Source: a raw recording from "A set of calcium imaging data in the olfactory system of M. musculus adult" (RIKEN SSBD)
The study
In vivo two-photon calcium imaging of the adult mouse olfactory system (sensory neuron cell bodies, their axon terminals in glomeruli, and mitral/tufted cells), comparing activity during nasal airflow and during odors at several dilutions.

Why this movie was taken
It is one of many recordings in that collection, not chosen for what it shows; the file name suggests a supplementary figure S4 and a carvone trial. A living, tracheotomized mouse is filmed in the olfactory bulb; the GCaMP3 signal is inferred to come from mitral/tufted cell dendrites in glomeruli. Odor: carvone, 1:1000 (inferred from the file name). Artificial sniffing, one cycle per 0.6 s (inferred). Both panels show the same 509 x 509 µm field (1.99 µm per pixel). Left: fluorescence in gray. Right: dF/F against the mean of 48-53 s, blurred: black no change, red +30%, yellow +80%, white +150% or more, blue -25%, cyan -50%. 88 frames, 0.429 s apart, each a 3-frame running mean, cover 39.9 to 77.3 s of an 81 s recording. Stimulus times were not recorded; onset near 55 s is inferred from signal timing in sampled trials of the series, and the offset is unknown. There is no motion or bleaching correction. Sniffs cannot be resolved; fast flicker or banding may be aliasing.

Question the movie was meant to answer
Does fluorescence change around the time of carvone delivery, and if so where, when, in which direction and for how long?

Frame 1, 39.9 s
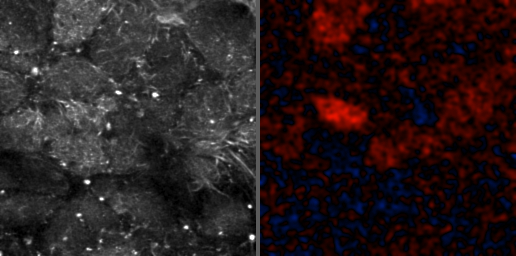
The dorsal olfactory bulb is seen here at its glomerular layer, where the rounded, fine-textured territories about 100 µm across are glomeruli, packed side by side and separated by darker gaps. From other work, each glomerulus collects the axons of sensory neurons expressing one odorant receptor. Those axons release glutamate onto the apical tufts of mitral and tufted cells, while periglomerular and short-axon cells adjust the gain and inhibit. If GCaMP3 is in mitral/tufted cells, as inferred, the neuropil signal reports dendritic calcium, and the thread-like processes at some glomerular borders are probably their dendrites. Carvone drawn in by artificial sniffing should excite the glomeruli whose receptors bind it, and may suppress others through local inhibition.

Odor is not expected for about 15 s, yet the bulb is not uniform. One glomerulus, in the upper part of a cluster left of centre, sits roughly 20-25% above its own later reference level, and a few others are raised by about 10%, including one nearby and one near the field's edge. Because the excess fills whole glomeruli, it probably reflects calcium shared by their tufts, perhaps driven by airflow, which in other work helps sustain glomerulus-specific resting activity (PMC13116878), or by ongoing activity. Bleaching or focus drift could add to the weak, diffuse excess. The mottled remainder is near noise.

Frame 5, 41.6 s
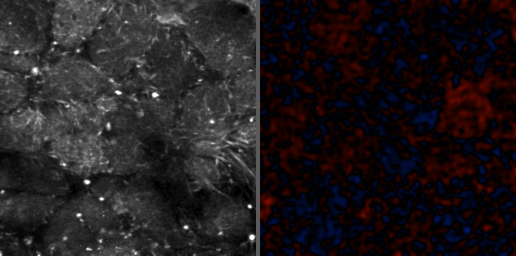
The odor-free bulb is showing brief, local calcium transients that subside glomerulus by glomerulus. The brightest glomerulus loses its 20-25% excess steadily and is near its reference level by 41.2 s. The raised glomerulus at the top of the field loses most of its weaker excess even sooner, by 40.8 s, leaving only a faint remainder. The glomerulus just below the brightest one starts slightly under reference, rises weakly at 40.3-40.8 s, then falls back. Toward the fibrous processes, another glomerulus is clearest around 40.8 s, at about 9%, and still modestly raised at 41.6 s.

These separate time courses, with anatomy steady, make bleaching or focus drift poor explanations for the strongest signals. Mitral/tufted tufts within a glomerulus probably shared a burst of input, then calcium was pumped out; GCaMP3 unbinding and the running mean would stretch the fall to about a second. Airflow-driven input or spontaneous activity could start such bursts, though aliased sniff rhythms could also contribute to the apparent sequence.

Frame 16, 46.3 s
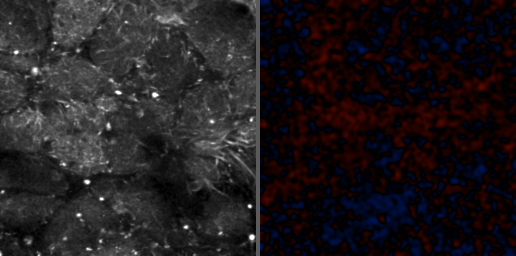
Without odor, the bulb keeps producing brief calcium transients, each largely confined to one glomerulus and arriving at different times. The glomerulus above the fibrous processes fades after 41.6 s, and a glomerular cluster left of centre rises by 43.3 s, with part of it still weakly raised at 45.5 s. The clearest event is in the glomerulus beyond those processes, near the corner: it is near reference at 43.3 s, about 10-15% up at 44.2 s, weaker by 44.6 s and back near reference by 46.3 s. Its neighbour beneath the processes is weakly raised at 44.6-45.5 s.

A fast rise and slower fall fits a shared burst in mitral/tufted tufts, followed by calcium clearance and GCaMP3 unbinding. The running mean would flatten a very short burst, so the true peak may have been higher. The staggered timing suggests separate inputs rather than a spreading wave, although aliased sniff rhythm could shape it.

By 46.3 s a glomerulus in the lower centre sits slightly below reference. Local inhibition could lower it, but so could greater activity during the later reference period.

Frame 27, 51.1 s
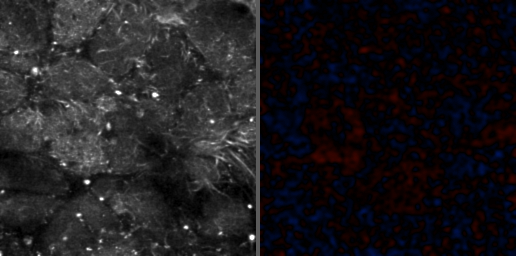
Still before the expected odor, the bulb keeps producing weak, glomerulus-by-glomerulus calcium fluctuations. The corner glomerulus fires again: it is raised at 47.2 s, fades through 48.5 s and dips slightly below reference at 49.4 s, about 3 s after its previous burst. The glomerulus above the fibrous processes is raised at 49.4-50.2 s, then slightly low at 51.1 s. The left-centre cluster is partly raised at 48.1 s, low at 50.2 s and partly raised again at 51.1 s, while the lower-centre glomerulus recovers from its dip to slightly above reference.

Recurrence in the same glomeruli suggests that shared input repeatedly recruits their mitral/tufted tufts, perhaps through airflow or intrinsic bursting, though aliased sniffing remains possible. Because 48-53 s defines the reference, the dips may be lulls between bursts rather than inhibition. Individual processes brighten briefly at 47.2 s, which could be dendritic calcium or slight tissue movement.

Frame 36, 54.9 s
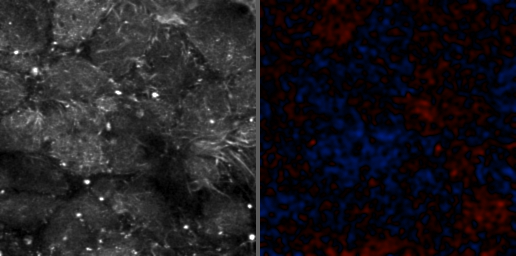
The bulb still shows the patchy, asynchronous activity of its odor-free state, with no carvone response by 54.9 s. The glomerulus above the fibrous processes swings from slightly below reference at 51.9 s to weakly raised at 53.7 s, and a patch on its inner side is raised at 54.5-54.9 s. The corner glomerulus rises again at 54.5 s and stays up, while the upper-left glomerulus is raised at 53.7 s, weaker at 54.5 s and partly back at 54.9 s. All these swings are only a few percent.

The inner neighbour of the left-centre cluster does something longer: from 53.7 s it sits about 4-5% below reference for over a second. The cluster itself only flickers, slightly low at 53.7 s, back at reference at 54.1 s and low again at 54.9 s. Their mitral/tufted tufts may be in a lull of excitation, or held down by periglomerular or short-axon cell inhibition. The cluster's activity at 51.1 s is part of its reference, which exaggerates its fall. Because these changes resemble earlier bursts and lulls, and come before the estimated onset, none can be assigned to odor.

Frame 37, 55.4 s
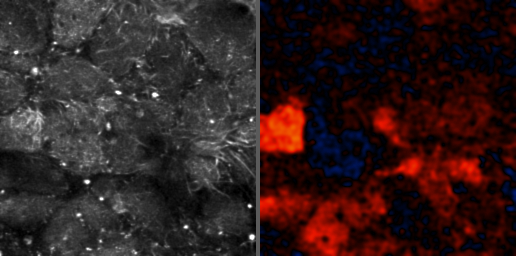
The bulb has probably begun its carvone response: within one frame, mitral/tufted tufts in several separate glomeruli gain calcium together, unlike the earlier staggered bursts. The glomerulus at the left edge rises most, from reference at 54.9 s to about 35% above it, enough to brighten its fibrous neuropil in the raw fluorescence. Glomeruli along the lower left, one below them, a small patch right of the left-centre cluster and the neuropil beneath the fibrous processes rise by roughly 15-25%. They start in the same frame, so no glomerulus can be said to fire first. This patchwork fits sensory axons with carvone-sensitive receptors releasing glutamate onto their own glomeruli. Since the running mean can include the next frame, true onset may be slightly later.

The strongest response stops sharply at the border with the left-centre cluster, which stays about 3% below reference. That dip was already present at 54.9 s and is no deeper than its ordinary odor-free swings, so it is not yet evidence of lateral inhibition. The corner glomerulus, still weakly raised from its earlier burst, barely changes and so does not join the early response.

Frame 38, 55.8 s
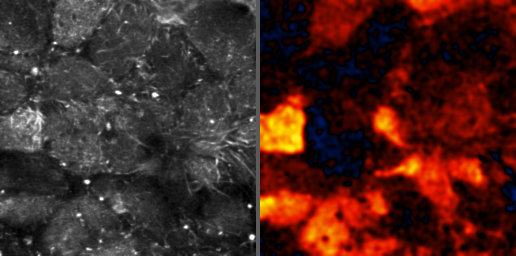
Carvone-driven excitation is building and recruiting more glomeruli. The left-edge glomerulus climbs from about 35% to 65% above reference. Those along the lower left, the one below them and the small patch right of the left-centre cluster at least double, to about 45-70%. The top-edge glomerulus joins strongly, at about 33%, and its neighbour toward the upper left weakly. Sensory axons are probably still releasing glutamate, so calcium may be entering mitral/tufted tufts faster than it is cleared. GCaMP3 binding and the running mean could equally stretch one abrupt input into this ramp.

Recruitment remains patchy and sharply bordered, as receptor-specific input predicts, and does not look like spillover from one focus. Tapered extensions from the small patch and from the neuropil beneath the fibrous processes brighten too, probably dendrites carrying the signal outside the tufts.

The left-centre cluster stays slightly below reference, yet its dip does not deepen as its neighbour intensifies. That gives no sign of lateral inhibition growing with the response, though steady inhibition remains possible.

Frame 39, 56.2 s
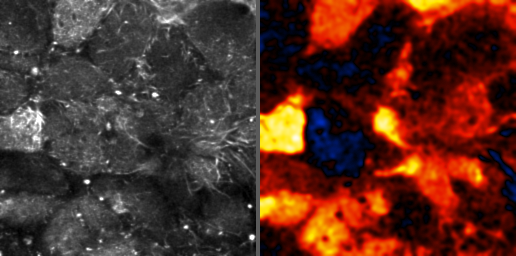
The carvone response is splitting into glomeruli that are slowing and others still climbing fast. Those along the lower left reach about 60% and the neuropil beneath the fibrous processes about 40%, both gaining less than in the previous frame, while the left-edge glomerulus and the small patch reach 90-100%. The upper-left glomerulus, weak before, more than doubles to about 40% across its territory, and the glomerulus above the fibrous processes rises to about 22%. Receptor affinity for carvone could set these differences, since weakly driven axons recruit their mitral/tufted tufts later. The left-edge glomerulus has climbed in three nearly equal steps, 35, 64 and 97%, which is what a three-frame running mean makes of one abrupt jump; the input may therefore have switched on suddenly. A narrow strand above the small patch also brightens, probably dendrites or a sliver of another glomerulus.

Part of the left-centre cluster now dips: its lower half goes to about 5% below reference and its outer strip to about 9%, while its upper inner part does not fall. Inhibition growing with the response, through periglomerular or short-axon cells, becomes more plausible, although loss of ongoing excitation could also explain it. Thin negative streaks along the fibrous processes may be slight movement.

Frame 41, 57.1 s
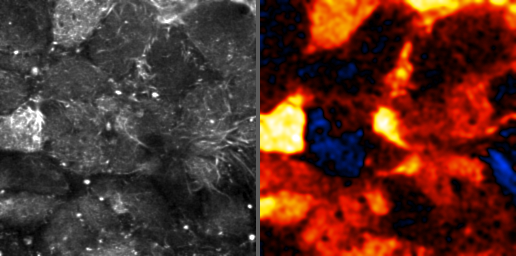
The carvone response is now diverging: some glomeruli still gain calcium while others have already peaked. The left-edge glomerulus climbs to roughly 115%, the upper-left one levels near 55%, and the dim territory below the left-edge glomerulus rises to about 20%. The small patch is nearly level near its peak. Meanwhile the glomerulus below the lower-left group falls from about 54% to 28%, and the tapered neuropil between the small patch and the fibrous processes fades too, while the glomerulus beneath the processes holds near 40%. Neighbours moving in opposite directions argue against bleaching or focus drift. Receptor adaptation, presynaptic inhibition of sensory terminals or periglomerular inhibition could cut the early responses short, while weaker or slower input prolongs others.

The thin negative streaks widen into a patch averaging about 12% below reference, deeper along the brightest diagonal process. The loss follows these processes rather than the outline of a glomerulus, so slight movement of the fibers out of focus remains as likely as a real fall in their dendritic calcium. The left-centre cluster stays low but deepens no further as its neighbour strengthens, so its inhibition, if any, does not simply track that neighbour.

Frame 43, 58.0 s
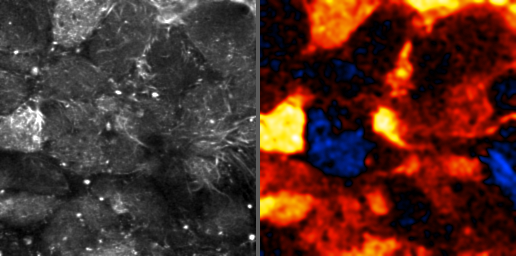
The carvone response is passing its peak in several glomeruli while a weak local suppression deepens. The left-edge glomerulus stops climbing and eases from about 115% to 100%, and the small patch declines slightly. The tapered wedge of neuropil between that patch and the fibrous processes falls fastest, from about 50% to 33%, while the upper-left and lower-left glomeruli hold nearly steady. A common odor offset should make all of them fall, so the mixture fits glomerulus-specific adaptation or presynaptic inhibition better, although differing calcium clearance could hide a shared offset.

The suppressed part of the left-centre cluster widens to fill more of its lower inner side and reaches about 9% below reference. This low signal therefore grows while the strongest excitation levels off. Slowly building or outlasting inhibition from periglomerular or short-axon cells could do this, but so could loss of ongoing input while calcium drains from the tufts. The loss along the diagonal processes deepens to about 16%; movement or a real calcium fall in the fibers cannot be told apart. The lower-centre glomerulus only slips back to reference.

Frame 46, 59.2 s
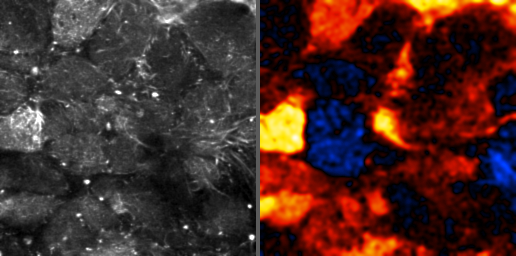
Carvone excitation is now waning in the moderately driven glomeruli, while the strongest one changes less. The upper-left glomerulus, roughly level until 58 s, slips from about 50% to 35%, and the small patch drops from about 100% to 80%. The neuropil beneath the fibrous processes and the glomerulus above them also fade, but the left-edge glomerulus stays near 95-105%. Odor is therefore probably still driving that glomerulus, while adaptation or presynaptic inhibition trims other input. Indicator saturation is an unlikely reason for its steadiness, because the same glomerulus read higher a few frames earlier.

The left-centre cluster stays about 9% low in its lower part, and its upper inner part now fills in at about 5%. The glomerulus above the cluster looks speckled and low but averages only 2-3% below reference. A shift that small is within what slight tissue movement could produce: the tissue has begun to creep by about half a micrometre, and the loss along the diagonal processes spreads at the same time. Inhibition spreading to that glomerulus is therefore possible but not shown.

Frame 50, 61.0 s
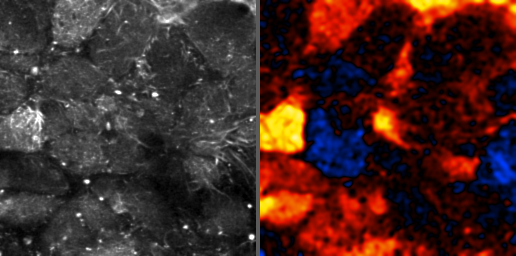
Carvone excitation is declining even in the strongest glomerulus, while other glomeruli decline at their own rates and suppression partly lifts. The left-edge glomerulus sags from about 95% to 80%, and the small patch, its tapered wedge and the strand above it slip as well, while the glomerulus above the fibrous processes sinks toward reference. Graded loss during continuing drive fits adaptation of sensory axons or presynaptic inhibition at their terminals. In other work, bulb responses weakened by a long odor exposure were traced to adaptation of the sensory neurons themselves (PMC4585128). The lower-left glomerulus falls little, so a shared odor offset is unlikely.

The neuropil beneath the fibrous processes reverses its fade, climbing from about 24% to 30% by 60.1 s and staying up within a sharper border. Its mitral/tufted tufts probably received a renewed burst, so adaptation alone cannot explain that glomerulus.

The upper inner part of the left-centre cluster returns to reference by 60.1 s, while its lower part and outer strip stay about 9% low. The cluster therefore probably contains more than one glomerulus, with separate inhibition or ongoing input.

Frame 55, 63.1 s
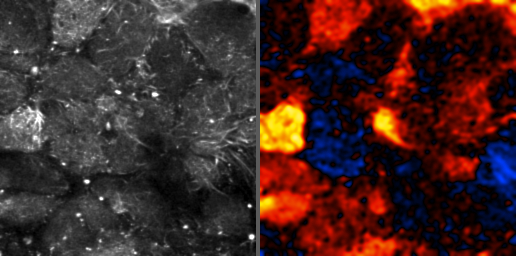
Carvone excitation persists about 8 s after the response began, while weaker glomeruli fluctuate around it much as they did before odor. The left-edge glomerulus eases from about 83% to 73%, still declining slowly, and the small patch stops declining near 65-70% as its tapered wedge brightens again. Continued but adapting sensory drive best explains this; both are well below levels they reached earlier, so the indicator is not saturated.

The glomerulus above the fibrous processes recovers from under 10% to roughly 16%, while the neuropil beneath them weakens from about 30% to 24%. These opposite changes suggest separate bursts of input to their mitral/tufted tufts; adaptation alone would not restore the first.

Suppression fluctuates too. The upper inner part of the left-centre cluster dips again by 62.3 s and recovers by 63.1 s, so its earlier return to reference was not a lasting release. The corner glomerulus becomes weakly low from 62.7 s, perhaps through reduced ongoing input or inhibition, though this is near noise and slight tissue movement could contribute.

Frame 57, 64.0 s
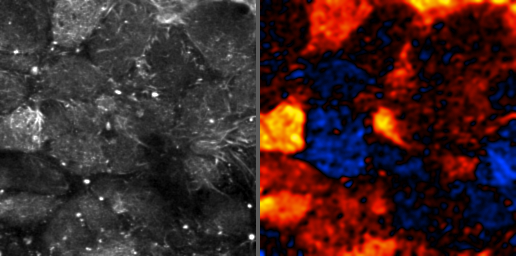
Several carvone-excited glomeruli weaken together for a moment. By 64.0 s the left-edge glomerulus has slipped from about 73% to 62%, the small patch and its wedge have dimmed, and the glomerulus above the fibrous processes has lost about half of its brief recovery. That last rise therefore looks like another short burst in its mitral/tufted tufts.

Low calcium becomes more continuous across the left-centre cluster, reaching about 11% below reference in its lower part. The glomerulus above it, the dim territory beneath the wedge and the corner glomerulus are also low, but only by 3-6%. Stronger periglomerular or short-axon inhibition could do this, as could a shared lull in ongoing input. The weaker dips are also small enough to come from the slow tissue shift of under a micrometre.

An odor offset might be starting, but the upper-left glomerulus strengthens slightly and the lower-left one nearly holds, so neither odor offset nor uniform bleaching explains everything. The cluster's low signal deepens as the left-edge glomerulus weakens, again arguing against inhibition that simply follows that neighbour.

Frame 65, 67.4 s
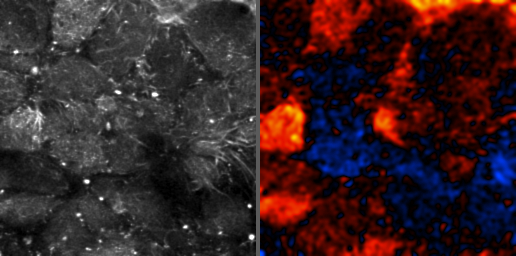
Carvone drive is probably being withdrawn at the end of this interval. The left-edge glomerulus recovers to about 70% and holds until 66.1 s, slips to about 59% by 67.0 s, then drops abruptly to roughly 40% at 67.4 s. In that same step the small patch, the lower-left glomerulus, the one below it, the dim territory above it and the neuropil beneath the fibrous processes all weaken. Such a shared fall, about 12 s after onset, fits sensory terminals releasing less glutamate while mitral/tufted tufts clear calcium, and it contrasts with the earlier selective declines. The recovery means the weakening at 64.0 s was a passing fluctuation, not the start of offset.

The lower part of the left-centre cluster stays about 10% low, eases briefly to about 6% at 66.1 s, is low again by 67.0 s, and does not rebound as its neighbour falls, so any inhibition outlasts that drive. Low signal also spreads through the dim tissue beneath the wedge toward the corner. Inhibition or lost ongoing input could do this, but a slight focus shift could add to both the spread and the shared fall, although the top-edge glomerulus and strand barely change.

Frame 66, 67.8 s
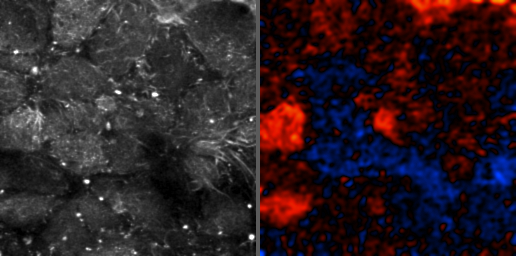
Carvone drive now appears to be ending across the responding glomeruli. The left-edge glomerulus drops again, from about 40% to 27% above reference, and the small patch fades with it. The upper-left glomerulus, the strand and the top-edge glomerulus, spared or nearly so one frame earlier, now weaken by a third to a half, while the glomerulus below the lower-left one and the neuropil beneath the fibrous processes sink close to reference. This strengthens the case for odor offset: sensory terminals probably release less glutamate, and mitral/tufted tufts clear calcium over about a second at most, a fall stretched by GCaMP3 unbinding and the running mean.

The lower-left glomerulus declines least, from about 28% to 23%, perhaps through slower clearance or lingering input. That unevenness, with anatomy steady, makes a focus shift less likely.

The left-centre cluster stays about 5% low, while the glomerulus above it hardly changes. The cluster's suppression therefore outlasts most of the excitation so far, as slow periglomerular or short-axon inhibition could, though reduced ongoing input remains possible.

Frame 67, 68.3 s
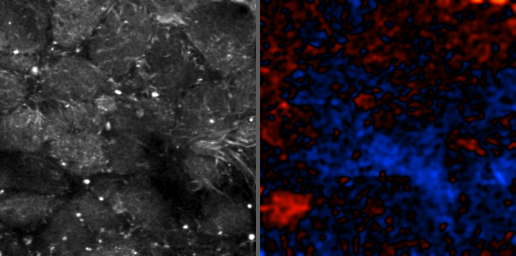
Carvone excitation has now nearly collapsed. The left-edge glomerulus, near 60% above reference at 67.0 s, falls from 27% to within about 5% at 68.3 s, leaving only a faint rim, and the small patch empties almost completely in the same step. The upper-left glomerulus returns to reference with scattered low spots. Such a rapid, shared fall strengthens the case for odor offset: sensory terminals probably stop releasing glutamate. Because the three-frame running mean would spread even an instant loss over this long, mitral/tufted tufts must clear their calcium in well under a second or so.

The lower-left glomerulus still holds roughly 20%, half of its level just before the fall. Because stronger neighbours have already cleared, GCaMP3 kinetics alone cannot explain this; lingering sensory input or local differences in calcium handling are more likely.

Low signal deepens to about 14% beneath the small patch, and the outer end of its wedge flips from raised to low. Much of this neuropil had been excited by the odor, so it is probably undershooting as ongoing input or firing drops, or inhibition is unmasked; a slight focus shift could add to it. The left-centre cluster stays low without rebound.

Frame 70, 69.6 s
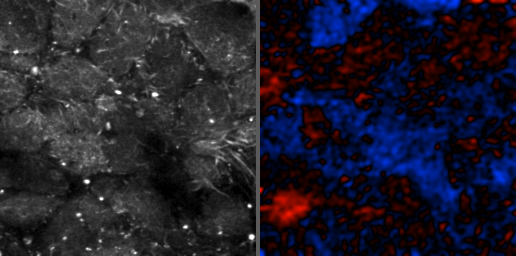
Glomeruli that carvone excited are now undershooting their pre-odor level. The upper-left glomerulus, at reference with scattered low spots at 68.3 s, becomes coherently about 12% low by 69.6 s and stops sharply at its border. The top-edge glomerulus falls even further, to about 16% below reference, while the left-edge glomerulus and the small patch become about 8% low. Calcium clearance alone would only return them to baseline, so ongoing firing in their mitral/tufted tufts has probably dropped. Post-odor inhibition, potassium currents left by strong firing, or adapted sensory axons supplying less airflow-driven input could each do this.

The outer strip of the left-centre cluster swings the other way, becoming about 5-7% raised, and the glomerulus above the cluster edges from slightly below to slightly above reference, a change near noise. This bidirectional, border-respecting switch argues against bleaching and makes a focus shift unlikely. It also means suppression outlasting excitation does not apply to every part of the cluster.

The lower-left glomerulus still holds roughly 15-20%, more in its core, favoring continued input over slow indicator decay.

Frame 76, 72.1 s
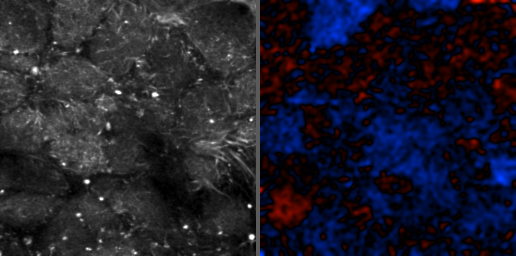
The bulb has settled into a slow post-odor state in which ongoing activity stays depressed in several glomeruli while one lingering response drains away. The upper-left glomerulus remains about 10-15% low across its territory, and the left-edge glomerulus, once the strongest responder, stays about 8% low without rebounding. Holding below baseline for over two seconds needs a sustained cause beyond GCaMP3 kinetics: slow inhibition, potassium currents or fatigued sensory axons all remain possible.

The lower-left glomerulus finally declines, from roughly 19% at 69.6 s to about 10% by 72.1 s. This gradual fall fits waning input, perhaps from carvone leaving the nasal mucus slowly at sensitive receptors, or recurrent excitation among its mitral/tufted tufts.

Low signal beneath the wedge becomes shallower and patchier, whereas that along the diagonal fibrous processes deepens slightly. Recovery is therefore local rather than bulb-wide, although movement of the fibers could hold the second one low. Weak lowering near the corner by 71.7-72.1 s is close to noise, and bleaching could contribute. The cluster's raised outer strip flickers, so its elevation is not a secure rebound.

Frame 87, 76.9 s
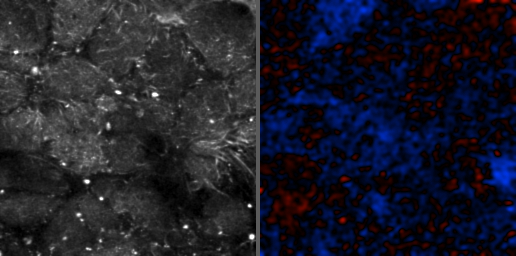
The bulb is relaxing slowly and unevenly toward its pre-odor state, with no new odor-like response. The lower-left glomerulus, the last carvone responder, loses its lingering signal gradually, fluctuating from about 10-15% to a patchy 5% by 76.9 s. A tail lasting some 9 s after the shared fall is far slower than the clearance seen in its neighbours, so its mitral/tufted tufts probably still receive waning input, although slow calcium clearance there remains possible.

The upper-left glomerulus stays about 10-15% low across its territory through 76.0 s, then looks patchier without its average recovering. Undershoot for over 6 s makes potassium currents alone a less likely cause; slow inhibition or reduced sensory drive fits better. The low signal along the diagonal fibrous processes shows no recovery.

Low signal beneath the wedge reaches through the left-centre cluster at 73.0-74.3 s, eases at 75.2 s and partly returns at 76.0 s. That waxing and waning by a few percent suggests ongoing network fluctuations on a lowered baseline. Slight tissue movement or bleaching may contribute, since the tissue has not fully returned to its starting position.

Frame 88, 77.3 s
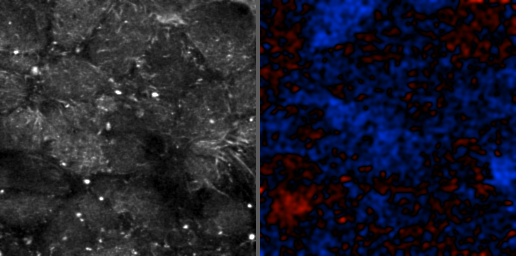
The bulb ends the movie still short of its pre-odor state, and its slow after-effects fluctuate instead of simply decaying. The lower-left glomerulus, patchy at about 5% above reference, refills to roughly 10%, somewhat more in its core. Swings of this size have occurred throughout its tail, so a small renewal of input to its mitral/tufted tufts, from sensory axons or recurrent excitation, is possible but cannot be separated from ordinary fluctuation.

The upper-left glomerulus is again coherently low up to its border, at about 12%, so its patchiness at 76.9 s was not the start of recovery. Low signal also deepens modestly around the small patch and in the upper part of the left-centre cluster, while that along the diagonal fibrous processes stays low. About 9 s after the shared fall, persistent inhibition or reduced airflow-driven input remains plausible. Opposite changes in separate glomeruli argue against bleaching for this step, but these weak changes span one frame, and bleaching or the slight tissue shift could still contribute to the lowered baseline.

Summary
In the olfactory bulb, sensory axons sharing one odorant receptor converge on a glomerulus and excite mitral/tufted tufts, while local interneurons adjust and inhibit that input. From 39.9 to about 55 s, single glomeruli produced weak, staggered calcium bursts of at most about 25%, probably from airflow or intrinsic activity. At 55.4 s several separate glomeruli rose together. The left-edge glomerulus reached about 115% by 57.1 s, then sagged to 60-70% by 63-67 s, while the glomerulus below the lower-left group and the tapered neuropil faded within 2-3 s and the glomerulus beneath the fibrous processes showed renewed bursts. This graded divergence fits differing receptor affinity, adaptation and presynaptic inhibition. The lower part and outer strip of the left-centre cluster fell to about 8-11% below reference during the response. Excitation collapsed across most responders between 67.4 and 68.3 s, probably at odor offset. The lower-left glomerulus stayed raised to the end, from about 20% down to 5-10%, whereas the previously excited upper-left and top-edge glomeruli undershot from about 69 s, showing that recovery was glomerulus-specific and incomplete.

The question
The movie answers this largely. Fluorescence clearly changes near the inferred delivery: several glomeruli rise together at 55.4 s, peak at about 56-58 s, decline at their own rates and mostly collapse by 67.8-68.3 s, so excitation lasts about 12-13 s. Part of the left-centre cluster falls during it, and low signal persists in places at 77.3 s. Two further carvone trials of the same field repeat the rise (54.9-55.4 s), the collapse, the cluster's fall of about 8-9%, the lower-left tail and the upper-left undershoot, so these are tied to the stimulus schedule. The low signal in the glomerulus above the cluster is only 2-3% and does not repeat. The loss along the diagonal fibrous processes repeats but follows the fibers, and the tissue shifts by under 1 µm in each trial, so movement could cause it. Without stimulus times or an air-only control, neither carvone causation nor exact latency is proven.

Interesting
1. The left-centre cluster falls beside the strongest responder without tracking it: it stays near 10% low while that neighbour loses half its response (57.1-67.0 s). This could mean inhibition from other glomeruli, or lost ongoing input. I am confident of the pattern, which repeats in three trials, but unsure of its cause. Local GABA receptor block, plus calcium imaging of sensory terminals, would separate the two.

2. The lower-left glomerulus keeps signal some 9 s after the shared fall (67.8 and 77.3 s), waning with fluctuations. Lingering carvone at sensitive receptors or recurrent tuft excitation could sustain it. I am fairly confident that indicator decay alone is too fast, because stronger neighbours clear within about a second. Comparing terminal with tuft calcium, and varying concentration and airflow after odor, would test this.

3. The upper-left glomerulus switches from excited to about 12% low from about 69 s. Slow inhibition or adapted sensory axons may reduce its ongoing activity; in other work, weakening after long odor exposure was traced to the sensory neurons (PMC4585128). I am fairly confident of the undershoot because its border is respected and it repeats across trials. Longer recordings, blank trials and sniff-synchronized imaging, with and without GABA receptor block, would test the cause.

